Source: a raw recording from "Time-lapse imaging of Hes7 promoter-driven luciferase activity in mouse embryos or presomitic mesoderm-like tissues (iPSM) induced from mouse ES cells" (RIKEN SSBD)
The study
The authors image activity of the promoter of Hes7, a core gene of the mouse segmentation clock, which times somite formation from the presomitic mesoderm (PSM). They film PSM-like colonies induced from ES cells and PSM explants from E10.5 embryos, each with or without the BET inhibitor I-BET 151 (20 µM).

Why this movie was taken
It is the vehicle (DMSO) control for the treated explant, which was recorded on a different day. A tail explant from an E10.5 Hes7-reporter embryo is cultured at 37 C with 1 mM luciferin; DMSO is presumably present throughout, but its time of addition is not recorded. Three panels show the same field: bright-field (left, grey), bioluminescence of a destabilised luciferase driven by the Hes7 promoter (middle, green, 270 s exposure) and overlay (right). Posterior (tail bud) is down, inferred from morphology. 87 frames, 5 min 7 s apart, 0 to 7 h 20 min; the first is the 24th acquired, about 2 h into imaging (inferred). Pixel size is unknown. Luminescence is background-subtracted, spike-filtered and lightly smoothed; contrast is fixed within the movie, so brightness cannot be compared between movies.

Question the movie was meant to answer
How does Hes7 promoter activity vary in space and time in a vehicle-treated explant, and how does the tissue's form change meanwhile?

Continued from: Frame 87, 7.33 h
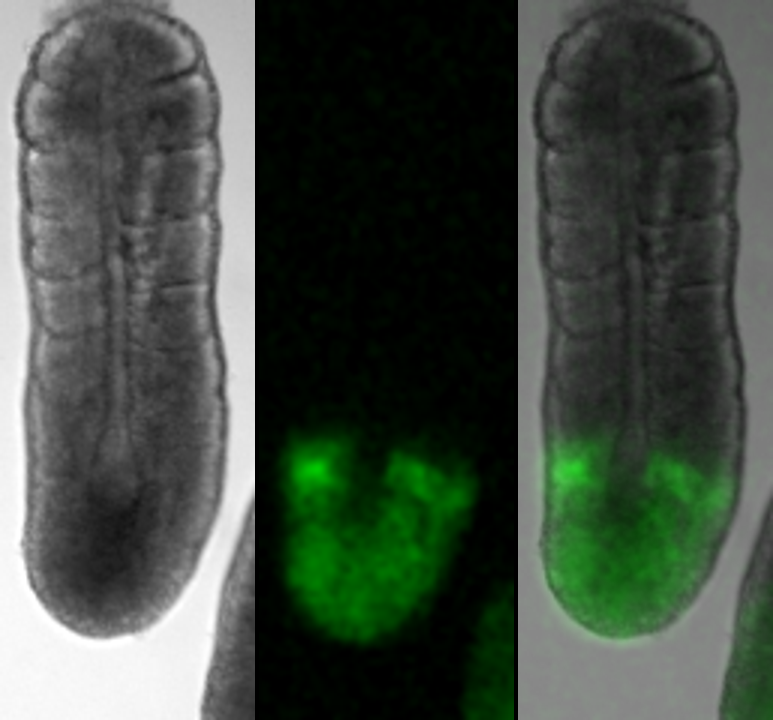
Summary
The mouse tail segments as Hes7 promoter activity cycles through its PSM. In known models, delayed self-repression drives each cycle, and a phase gradient makes successive cells switch on as a forward wave.

At 0 h an old wave lingered as paired anterior bands while a new one was already leaving the tail bud. The new wave formed a U by 1.2 to 1.7 h, then slowed, split into bands by 2.3 h and faded in place by about 3.8 h. The second wave began near 2.7 to 3.2 h, condensed at 4.4 to 5.0 h and was gone by 6.4 h. The third built up in the tail bud from about 5 h, climbed the strips from 5.8 h and was condensing at 7.3 h. The waves weakened: total luminescence at the third peak was a little under half that at the first.

Boundaries formed in tissue ahead of the bands where Hes7 activity had ended or was ending. The third, faint from the start, sharpened by about 1.5 h. The fourth appeared at 2.3 to 3.3 h and the fifth at 4.1 to 4.7 h. Meanwhile the tail lengthened, narrowed somewhat and its older somites became more rounded at their lateral edges.

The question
The movie answers the descriptive question clearly. Hes7 promoter activity repeats about every 2.7 hours (2.5 to 3.1 depending on position): it starts in the tail bud, climbs both strips and stops as paired bands that fade without advancing. The 1.70, 3.24, 5.03 and 7.33 h frames show the U, the handover, the arrested bands and the next condensation. Each wave stops farther back than the last as about three boundary pairs are added or completed and the tail extends, best seen by comparing 0, 5.03 and 7.33 h. The period rests on a few incomplete repeats in one explant, and the falling brightness could reflect promoter activity, luciferin or tissue health. The movie alone cannot show an I-BET 151 effect, or whether DMSO alters the clock. In the companion I-BET 151 movie the signal rises once into a lasting U and decays, without splitting into bands or repeating, but that is one explant filmed on another day.

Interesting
1. The same strip leads in all three waves, by about 25 minutes, or a sixth of a cycle. Left-right synchrony may be set early and corrected slowly. I am confident of the Hes7 lag, but the furrows do not follow it: the fourth showed first on the lagging strip, the fifth on the leading one. Tissue density and focus affect when a furrow becomes visible. More explants and depth-resolved imaging would separate biology from tilt.

2. The unsegmented and Hes7-active domains shorten: the arrested front lies about 30% closer to the tail tip at 7.33 h than at 1.70 h. Boundaries probably advance faster than the tail bud supplies cells, either normally or because of culture. In chick embryos the PSM shrinks this way as ingression slows while somites keep forming (PMC4384752). The shortening is fairly certain, its cause here is not. Cell tracking, with FGF and Wnt readouts and age-matched embryos, would test this.

3. The tail bud never goes silent, although anterior bands clear almost fully. Its leading side and midline stay high from the first wave into the second, with no dip between them, then fall to about half near 4.8 h and recover by 6 h; lagging-side posterior tissue does dip between the first two waves. Tail bud cells may be imperfectly synchronised or keep a higher baseline. Confidence is moderate, because overlapping depths and lingering luciferase could fill the trough. Single-cell imaging of a fast-turnover Hes7 reporter, with Notch perturbed, could distinguish these.

